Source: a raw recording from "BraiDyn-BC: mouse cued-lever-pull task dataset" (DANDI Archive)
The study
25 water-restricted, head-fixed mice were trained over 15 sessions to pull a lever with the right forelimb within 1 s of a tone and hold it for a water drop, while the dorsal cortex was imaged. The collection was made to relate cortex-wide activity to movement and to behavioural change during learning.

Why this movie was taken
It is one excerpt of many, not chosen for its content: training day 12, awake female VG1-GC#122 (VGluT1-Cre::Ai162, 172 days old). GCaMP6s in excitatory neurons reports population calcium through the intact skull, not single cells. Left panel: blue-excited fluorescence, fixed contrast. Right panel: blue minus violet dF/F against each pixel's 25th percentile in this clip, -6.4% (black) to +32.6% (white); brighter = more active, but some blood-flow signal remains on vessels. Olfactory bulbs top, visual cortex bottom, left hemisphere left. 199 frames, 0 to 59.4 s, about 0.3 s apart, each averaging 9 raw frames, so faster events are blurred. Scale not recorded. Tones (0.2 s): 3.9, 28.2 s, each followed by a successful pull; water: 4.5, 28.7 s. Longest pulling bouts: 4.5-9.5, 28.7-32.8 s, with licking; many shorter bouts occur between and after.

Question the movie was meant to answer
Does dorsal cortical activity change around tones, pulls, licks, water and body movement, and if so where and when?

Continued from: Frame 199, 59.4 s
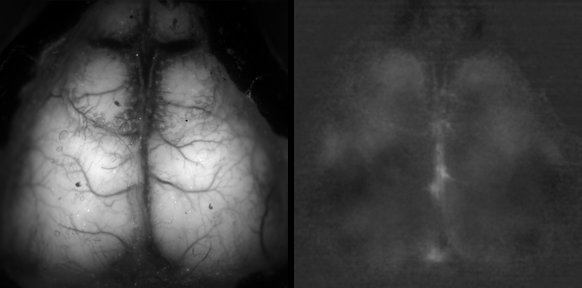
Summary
Excitatory neurons in dorsal cortex, coupled across hemispheres and driven by thalamus and arousal, switched within about a second among a few mostly bilateral patterns. GCaMP6s reports their pooled calcium and prolongs brief bursts.

Most of these switches accompanied actions. Nearly all larger activations fell within about half a second of a pull, usually with licking, whether cued (4.2-5.1, 28.8-29.4 s) or self-initiated (15.3, 17.4, 24.3, 35.1, 36.9-37.2, 41.1, 51.9, 55.5 s). The usual order was quiet limb cortex before the pull, frontal and face-region activity at its start, then limb cortex, peaking about 0.6 s after onset and persisting while the body moved (to 33.0 and 45.0 s). Only the first cued bout was clearly strongest in the left limb area, opposite the pulling forelimb.

Visual cortex led some uncued pulls by several tenths of a second (17.1, 34.8 s; a small arc at 23.7-24.0 s). Strong events at 27.3 and 57.9 s had no pull or lick within a second. Regions therefore share drive without acting as one unit.

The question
Largely yes for movement, only partly for tone and water. Cortex-wide signal steps up by about 6% dF/F around uncued pulls, more than at randomly shifted times, and steps also align with pulls in other sessions and another mouse. Limb cortex and the olfactory bulbs follow measured body movement closely (rank correlation about 0.75), while barrel, medial frontal and visual cortex do not. In the first trial activation begins in the tone's frame, before licking, pull and water; in the second, cortex stays low at the tone (28.2-28.5 s) and rises as pull, lick and water coincide. Two trials cannot isolate a tone or water response, and similar activations without either show that neither is required. Pull and licking nearly always come together, so they cannot be separated. The sinus brightens at every pull, so some movement-linked blood or motion signal remains.

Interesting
1. Visual and medial frontal cortex can rise before a self-initiated pull (17.1, 23.7-24.0, 34.8 s), fully or only in an arc around a dimmer centre, perhaps higher visual areas. Preparation, arousal or visual input could drive it. In other mice, cortical activity predicts self-initiated pulls seconds ahead (PMC9671502). Abnormal synchrony is less likely, since such events usually favour anterolateral cortex over visual cortex (PMC5604087). The order is fairly certain, its cause not. Retinotopic mapping, darkness and electrophysiology would test it.

2. Limb cortex is unusually quiet about 0.3 s before uncued pulls, and the deepest dips (36.3, 58.8 s) lift largely within 0.3 s, shortly before or at pulls. Stillness, recurrent inhibition or lost thalamic drive could cause this. I am moderately confident that spiking falls, less sure why. Limb video with laminar, interneuron and thalamic recordings, plus better blood correction, could separate these.

3. Olfactory bulbs often rise about 0.9-1.2 s after frontal activation (25.2, 38.1, 42.0 s), but not after 35.1 or clearly after 57.9 s. Their link to body movement suggests sniffing with some movements; confidence is moderate for the link, low for sniffing. Breathing and whisker recordings, with nasal airflow blocked, would test it.

